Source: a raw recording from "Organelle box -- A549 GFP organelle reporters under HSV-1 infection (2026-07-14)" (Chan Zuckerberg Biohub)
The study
Live A549 human lung adenocarcinoma cells, each well carrying one GFP-tagged organelle marker, are filmed either uninfected or after adding mCherry-tagged herpes simplex virus 1 (HSV-1) at MOI 3, on a spinning-disk confocal.

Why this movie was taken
It is one of 32 infected fields (wells C1, D1) for this marker, alongside 16 uninfected fields (A1, B1). The collection records organelles, cell shape, viral signal and nuclei together; this field was not chosen for what it shows. Four panels show the same field: top left, GFP-NCLN, an endoplasmic reticulum marker (maximum projection, which may not span the whole cell depth); top right, label-free phase, one plane; bottom left, viral mCherry, which fills infected cells, one plane; bottom right, Hoechst (DNA), one plane. There are 7 frames, at 0, 3, 6, 9, 12, 15 and 18 h after virus addition; 0.351 µm per pixel. Cells can move, divide or detach unseen between frames. Fluorescence is reduced in size, with gamma 0.7 and fixed contrast; the brightest parts can saturate. Bleaching, drift and focus are uncorrected.

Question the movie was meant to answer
Over 18 h after HSV-1 is added, do the endoplasmic reticulum marker, cell shape, viral signal and nuclear DNA stain change, and if so when and in which cells?

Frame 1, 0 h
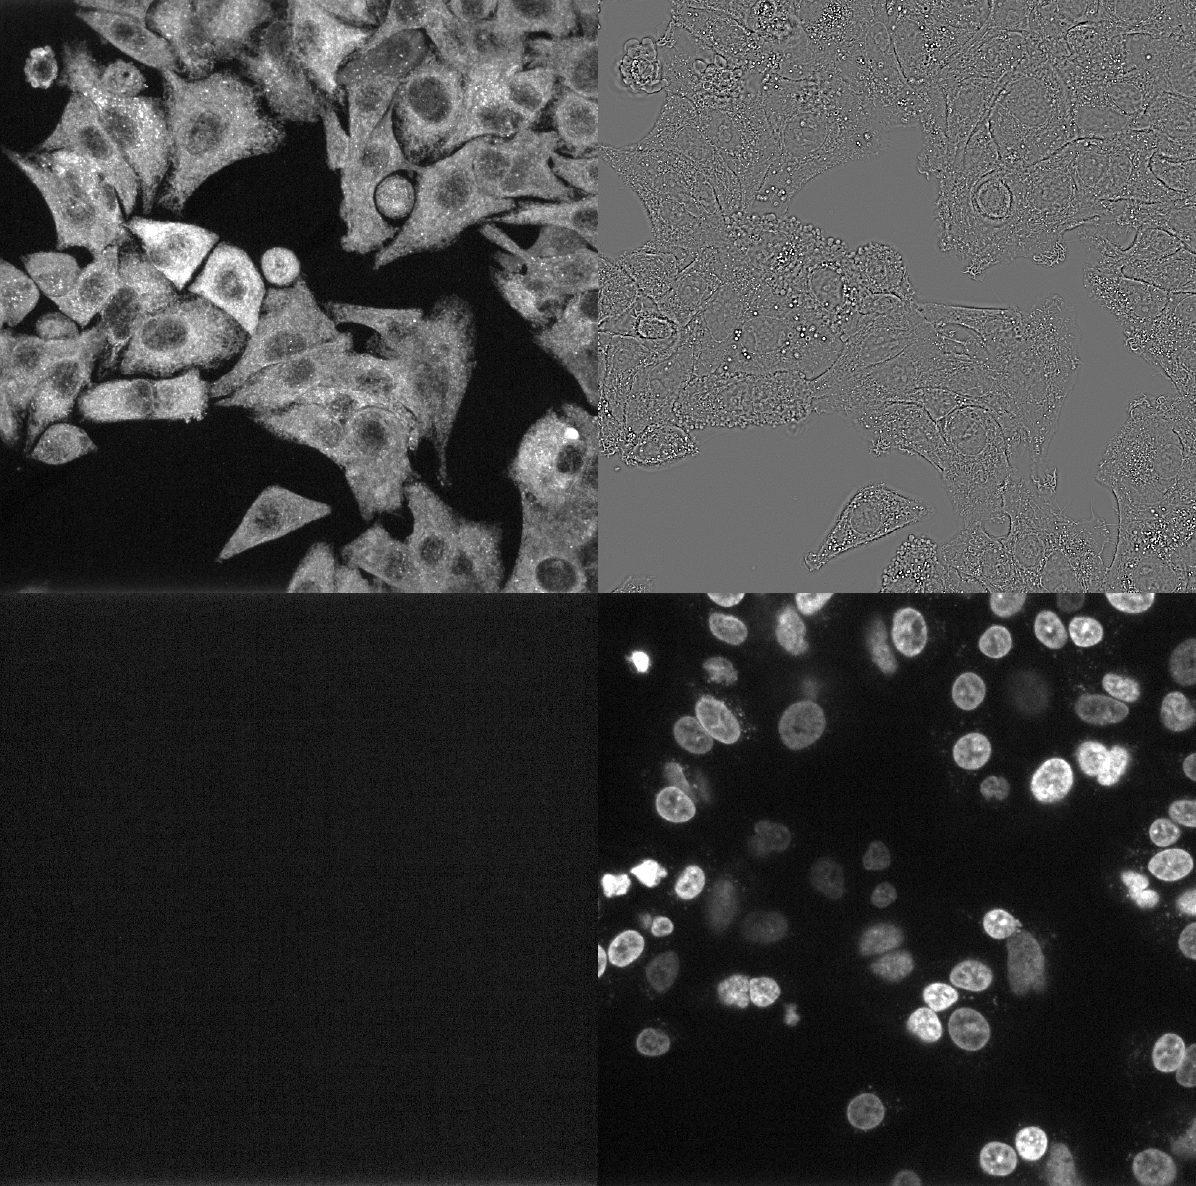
A549 cells are flat, adherent lung epithelial cancer cells, and here they carry GFP on nicalin (NCLN), an ER membrane protein that in other work forms part of the translocon machinery inserting multi-pass membrane proteins. The ER is continuous with the nuclear envelope, so it matters twice to HSV-1: viral glycoproteins are made there, and new capsids leave the nucleus through the envelope's two membranes. After entry, HSV-1 capsids normally travel along microtubules to nuclear pores and release DNA, and viral genes are then expressed in a cascade, with replication compartments displacing host chromatin. The experiment asks when each cell reaches these stages and what happens to its ER, shape and DNA.

At 0 h no cell shows viral mCherry above background; virus may be bound or entering, but viral expression is not detectable. NCLN fills the cytoplasm as a finely granular network around darker nuclei, and most cells are well spread in islands with open gaps. Two compact neighbours are brighter, probably from higher expression or greater thickness. Most nuclei are smooth ovals with textured chromatin; dimmer ones may lie out of plane. A few rounded cells and small, intensely stained or irregular nuclei already exist, so later rounding or condensation cannot automatically be blamed on virus.

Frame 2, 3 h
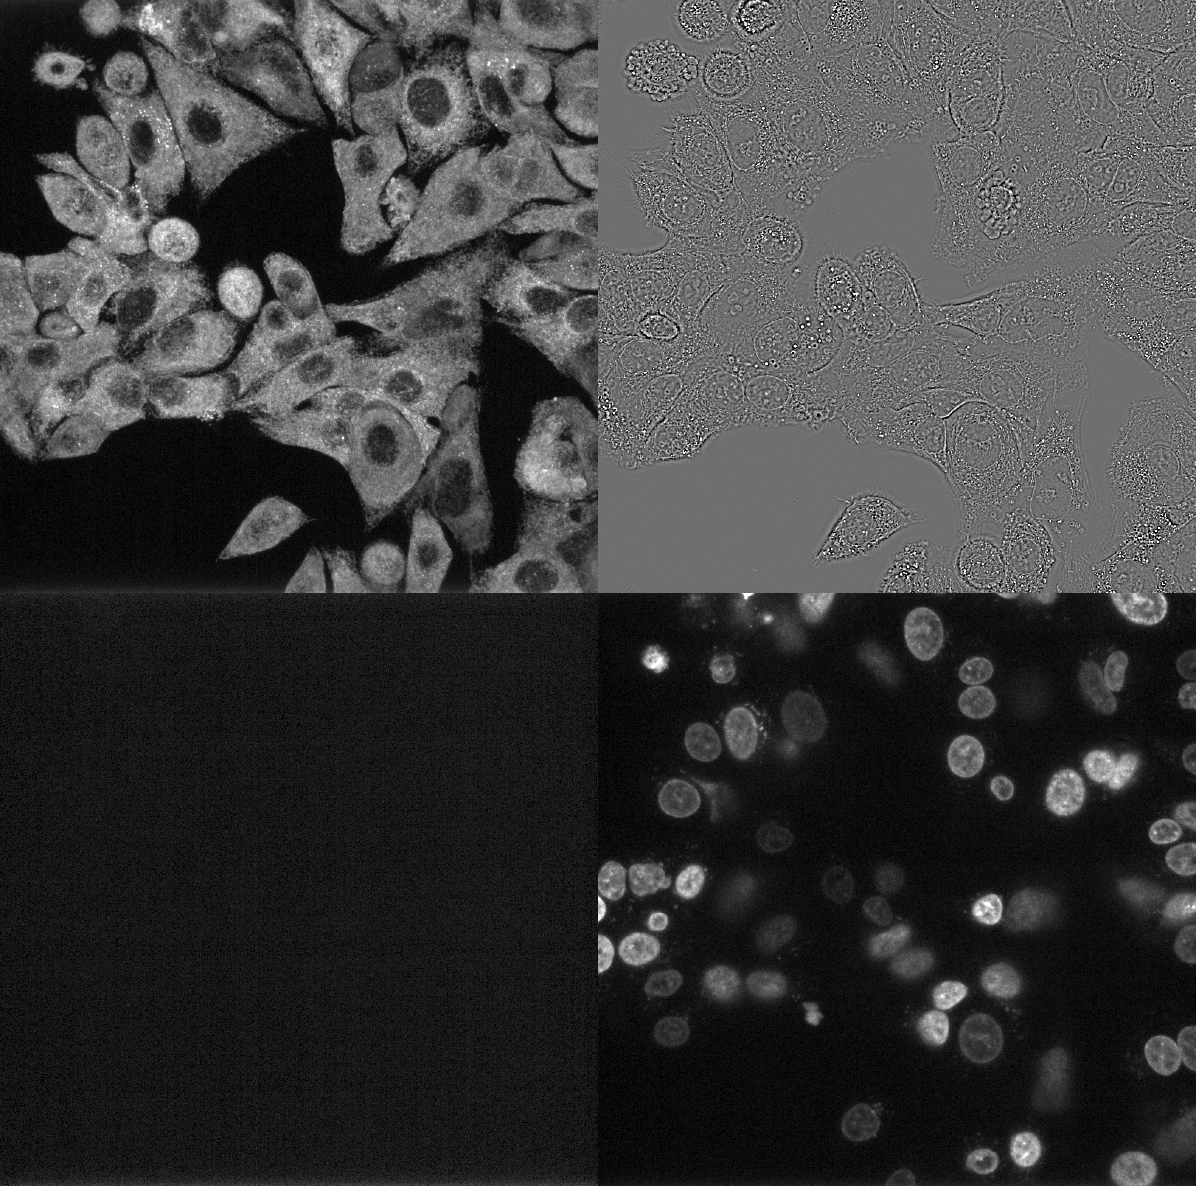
The infection is still nearly silent at 3 h: no cell is clearly mCherry-positive, although one rounded cell at the field's upper edge may be at the detection limit. Virus may be entering, or making early products below detection, which fits a viral cascade that takes hours to build a visible signal.

Some cells are reshaping anyway. The two compact, NCLN-bright neighbours have probably rounded up in place, since rounded cells now sit over dim oval nuclei at the same positions. Their nuclei show no obvious chromosome condensation, so mitosis is not evident; early viral effects or stress could both explain the rounding. Another cell, spread at 0 h with a filled nucleus, has also rounded, and its DNA now forms a rim and one clump around a darker interior. This may be the first sign of chromatin displacement. The round cell wedged between two spread cells is covered in blebs, but blebbing alone does not establish death.

Most cells keep a granular ER network around filled nuclei. Together they still cover about 68% of the field, as at 0 h, so there is no field-wide retraction or chromatin response yet.

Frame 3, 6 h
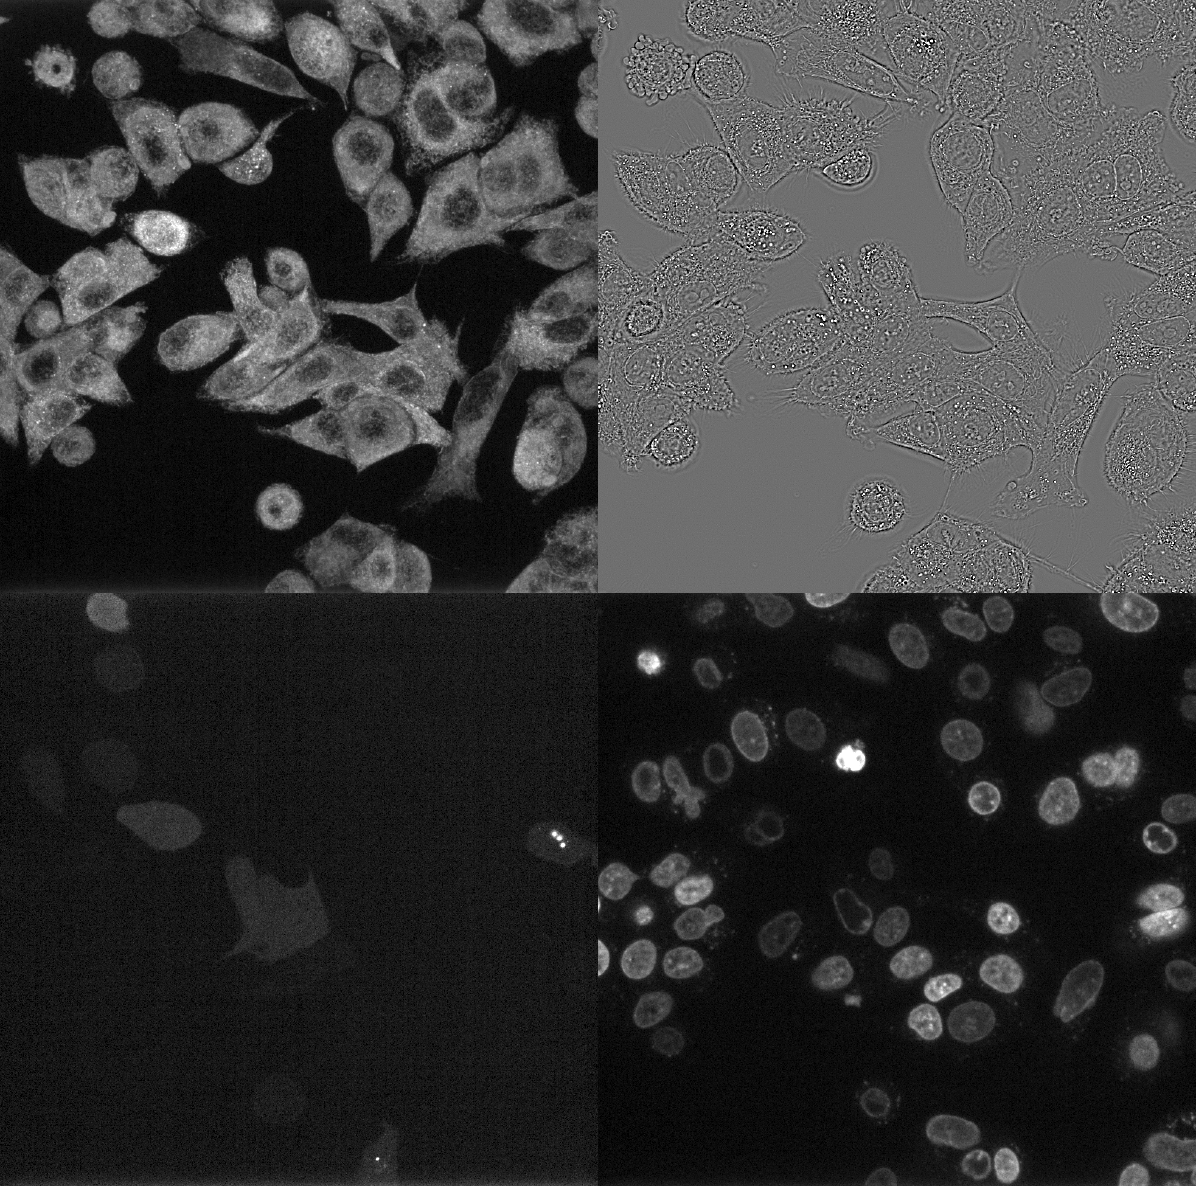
Between 3 and 6 h, viral gene expression becomes detectable in a minority of cells, about 12% of the NCLN-labelled area, with mCherry ranging from moderate to barely visible. Several cells that had rounded by 3 h are among these first expressors. The staggered onset fits unequal viral dose or cell state.

Nuclei are reorganising in the same cells. DNA stain forms a rim around a dark interior in the NCLN-bright cell, part of the central mCherry-positive group and the isolated cell that was spindle-shaped and has rounded. Expanding replication compartments pushing host chromatin outward would explain this. Two mCherry-positive cells have bright puncta over rimmed nuclei, possibly viral protein accumulating there. A few rimmed nuclei lack clear mCherry, so detectable signal may lag.

The whole population is retracting: cell cover falls from about 68% to 53% of the field, including mCherry-negative cells, leaving fibres and wider gaps. Cells in uninfected fields keep spreading over this interval, so ordinary movement does not explain it; undetected infection or exposure to the inoculum could. NCLN remains granular without consistent ER reorganisation. One mCherry-negative cell has a compact, fragmented nucleus although its cell body persists. The cell that was blebbed at 3 h has probably respread.

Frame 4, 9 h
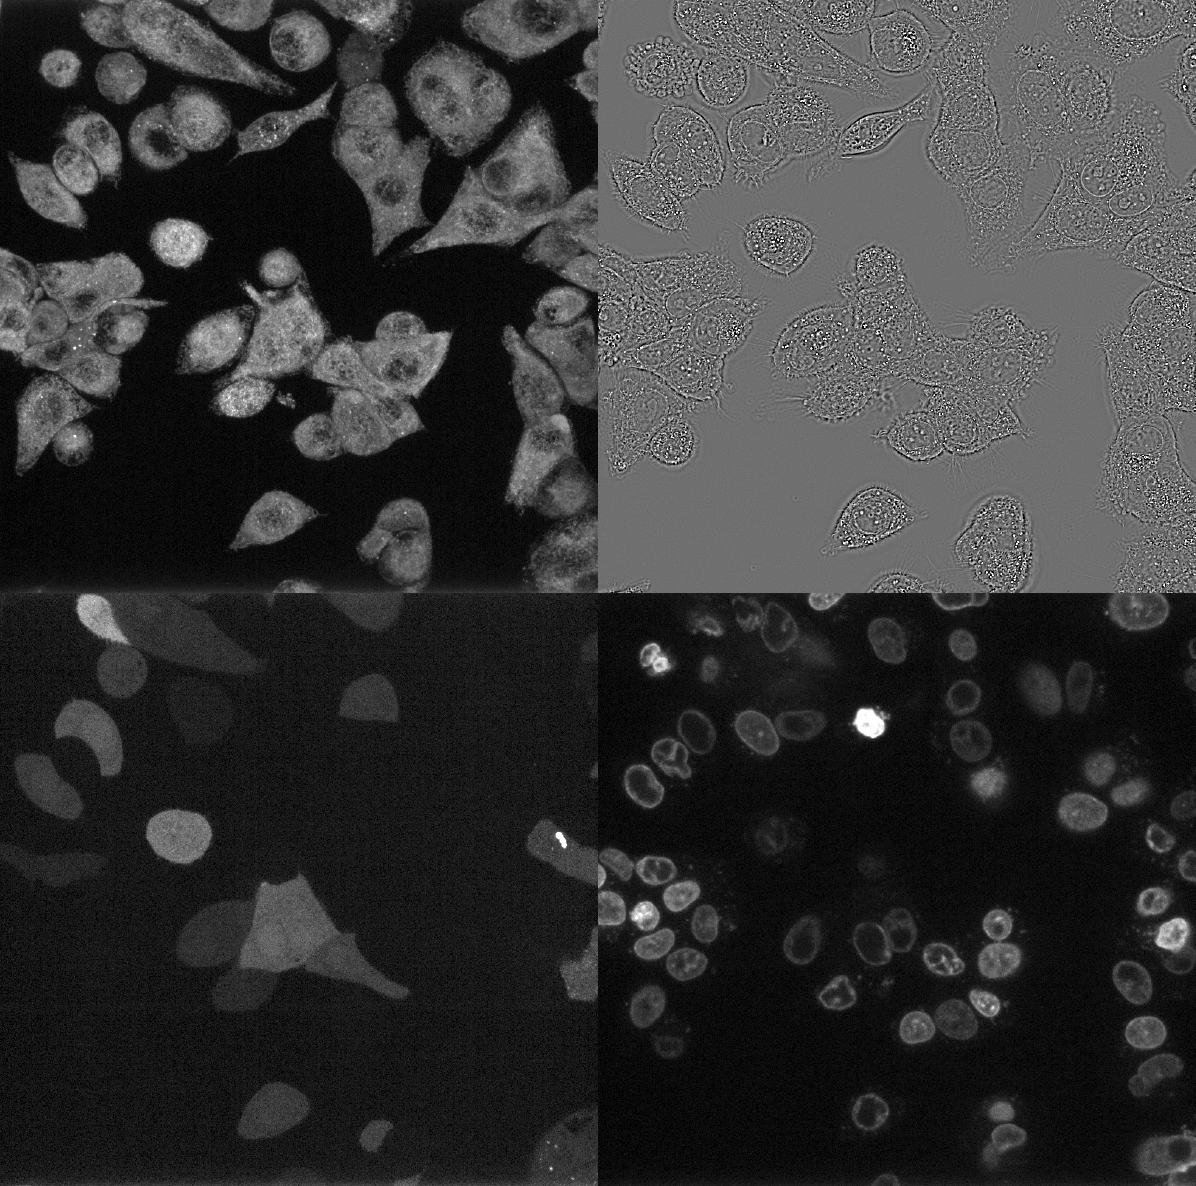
Infection is now advancing rapidly but still out of step: mCherry has intensified in early expressors and appeared in many more cells, so the positive share of the NCLN-labelled area roughly triples, from about 12% to 37%. Many infected nuclei now have thin DNA-stained rims and dark interiors. In the large, newly positive cell at the lower edge, a single round DNA-poor zone about 8 µm wide has opened in a nucleus that was filled at 6 h, as expected of a growing replication compartment displacing host chromatin. Chromatin change can come first: a rounded cell cupped by an mCherry-positive neighbour has clumped, marginated chromatin while its mCherry is still at background.

In the punctate cell beside the large right-hand island, the puncta now form one elongated bright body over its rimmed nucleus, possibly accumulated viral protein.

Several mCherry-positive cells have become compact, and NCLN now covers their nuclear region almost evenly. ER stacked above the nucleus in thicker cells could explain this without ER remodelling. Shape is not a one-way readout, because the isolated infected cell has respread while its nucleus stays rimmed. The mCherry-negative cell with the condensed nucleus has elongated, so it is not simply disintegrating.

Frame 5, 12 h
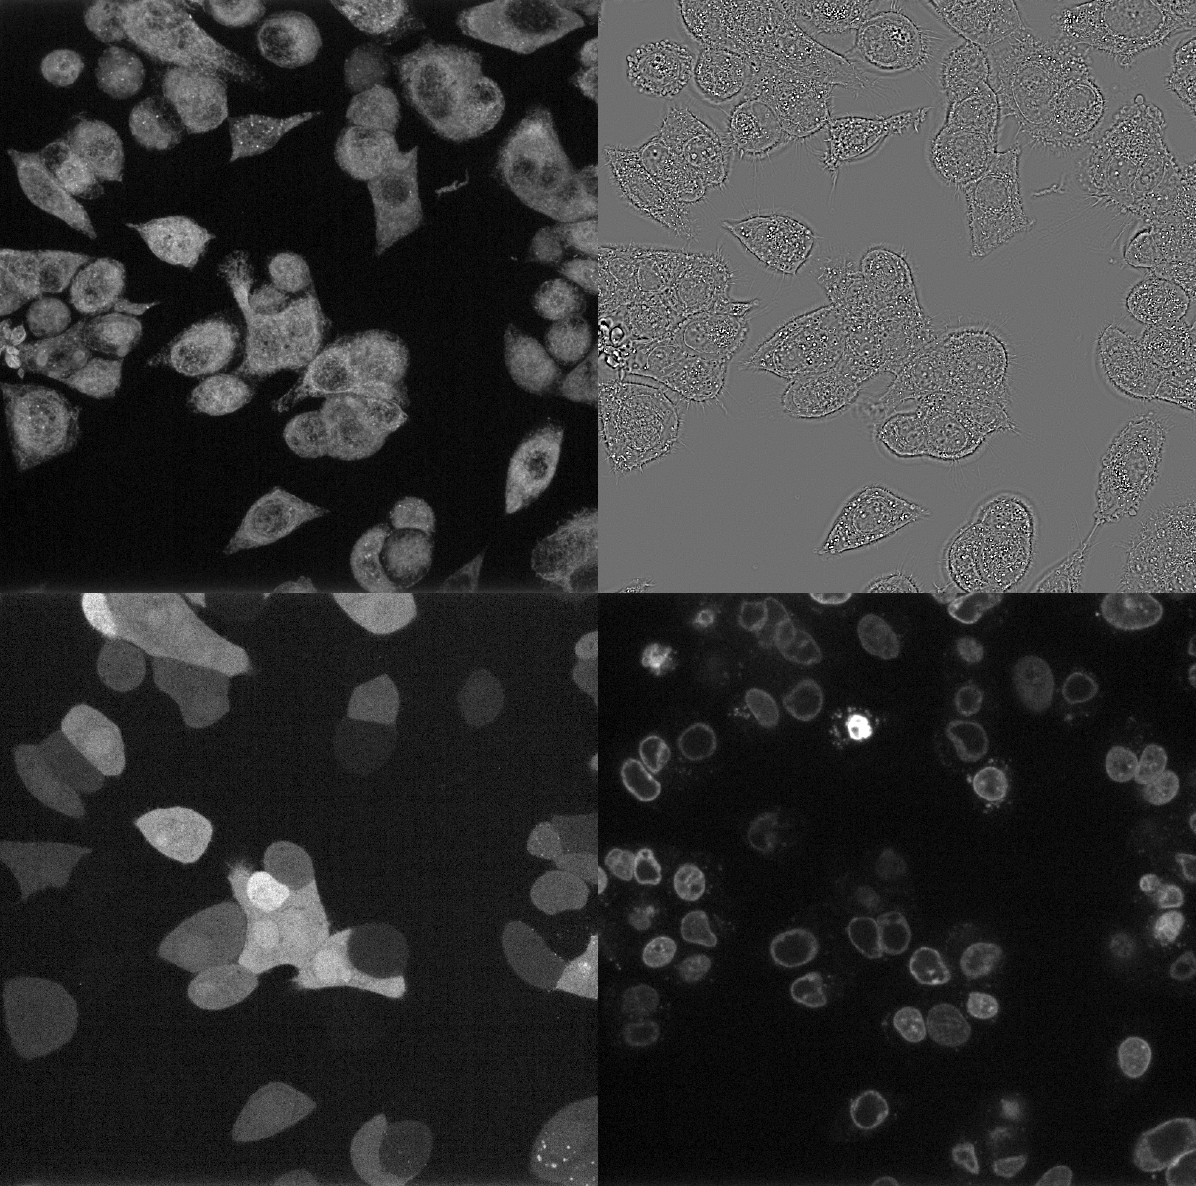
Infection now involves most of the field: about 63% of the NCLN-labelled area is mCherry-positive. Early expressors have brightened sharply, as expected from continuing viral gene expression, and many mCherry-negative cells have crossed the detection threshold. In the central group, mCherry looks denser over some nuclei, suggesting nuclear enrichment or simply thicker cell regions. Chromatin displacement can be followed within one nucleus: in the large cell at the lower edge, the DNA-poor zone has grown from about 50 to at least 130 µm², squeezing host DNA into a crescent at one end. Several mCherry puncta lie over that crescent. By contrast, the clustered nuclei of the upper-right mCherry-negative cells remain filled, so infection stages still coexist.

The right-hand island has contracted into rounder cells and an isolated spindle cell, while the brightly infected isolated cell has elongated again. NCLN persists as a granular network, with no infection-specific ER collapse evident. Some infected nuclei are outlined again, supporting thickness as the cause of their earlier even coverage.

At the left edge, shrivelled fragments suggest cell death without clear mCherry. The large bright viral body is no longer seen, but that cell's nucleus has left the imaged plane too, so loss of the body is not shown.

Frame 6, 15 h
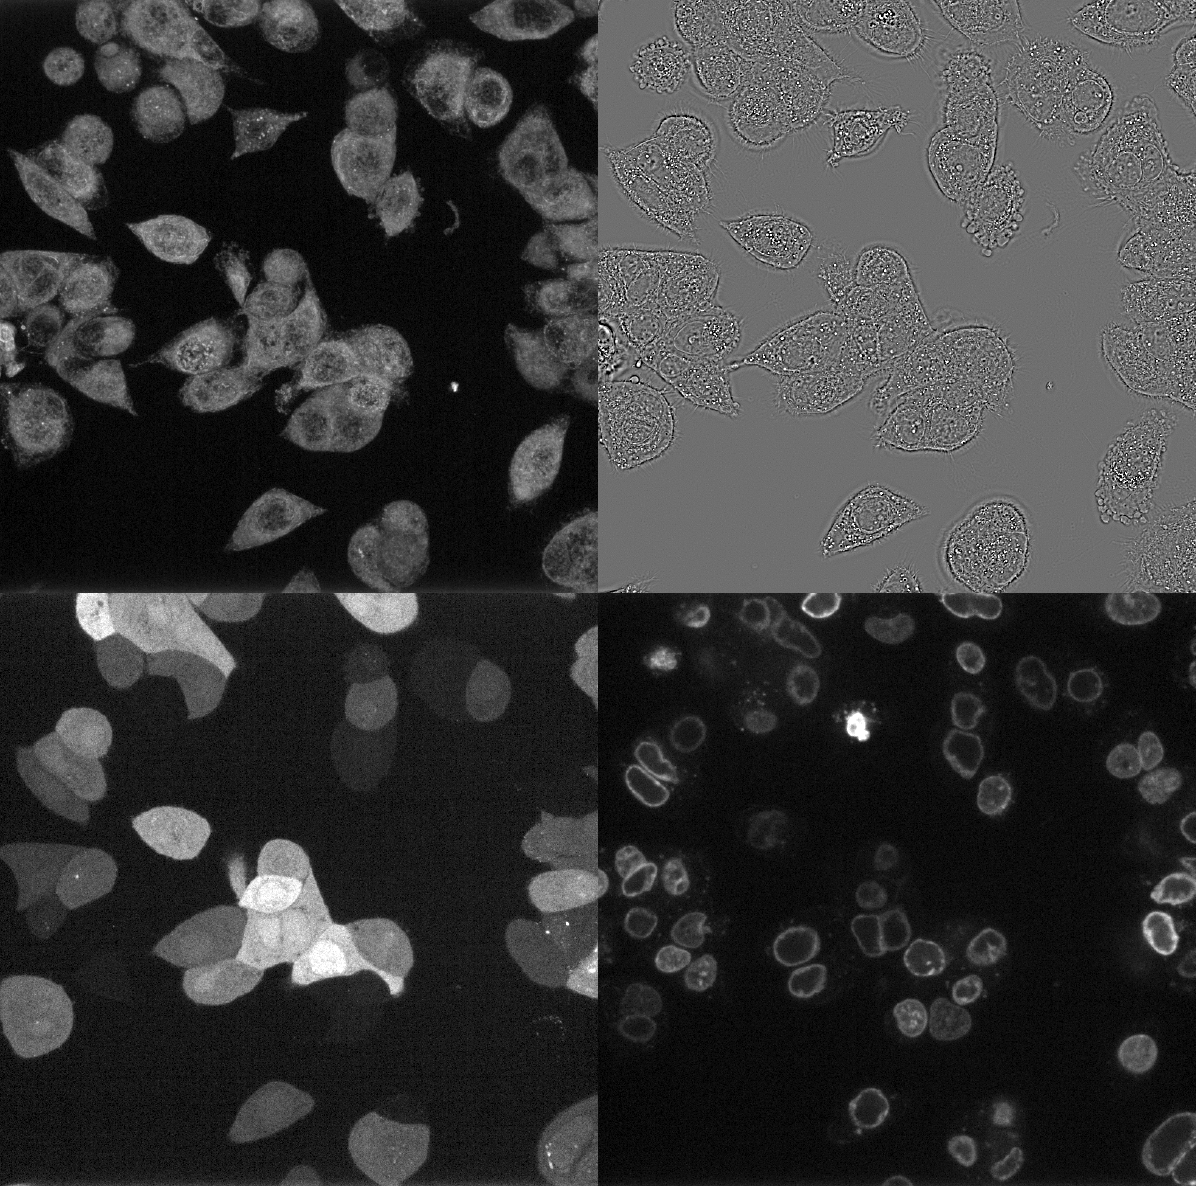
By 15 h infection is deepening in established cells while still starting in others, reaching about 77% of the NCLN-labelled area. Early expressors are brighter, the round cell against the central group has gone from faint to clearly mCherry-positive, and several more cells are just detectable. One of these, the large cell beside an earlier-positive neighbour in the upper-right cluster, had a filled nucleus at 12 h and now has a darker interior with a DNA rim, consistent with replication compartments expanding as viral expression becomes visible.

Nuclear mCherry enrichment is now more convincing: in the central group and in the large cell at the lower edge, the signal follows the outlines of hollow nuclei. In the latter, bright puncta line the inner side of the DNA rim, suggesting viral assemblies at the nuclear edge, though the reporter's exact form is unknown.

Blebbing is most obvious in cells without clear mCherry. The cell that blebbed at 3 h and then respread has contracted into a blebbed body again, and two others have blebbed edges, yet their nuclei remain filled. One of these, the isolated spindle cell, now carries an arc of mCherry puncta along its edge without cytoplasmic signal. These are probably particles or debris from infected neighbours on its surface, because viral expression would be expected to fill the cell. NCLN stays granular, with no infection-specific ER collapse.

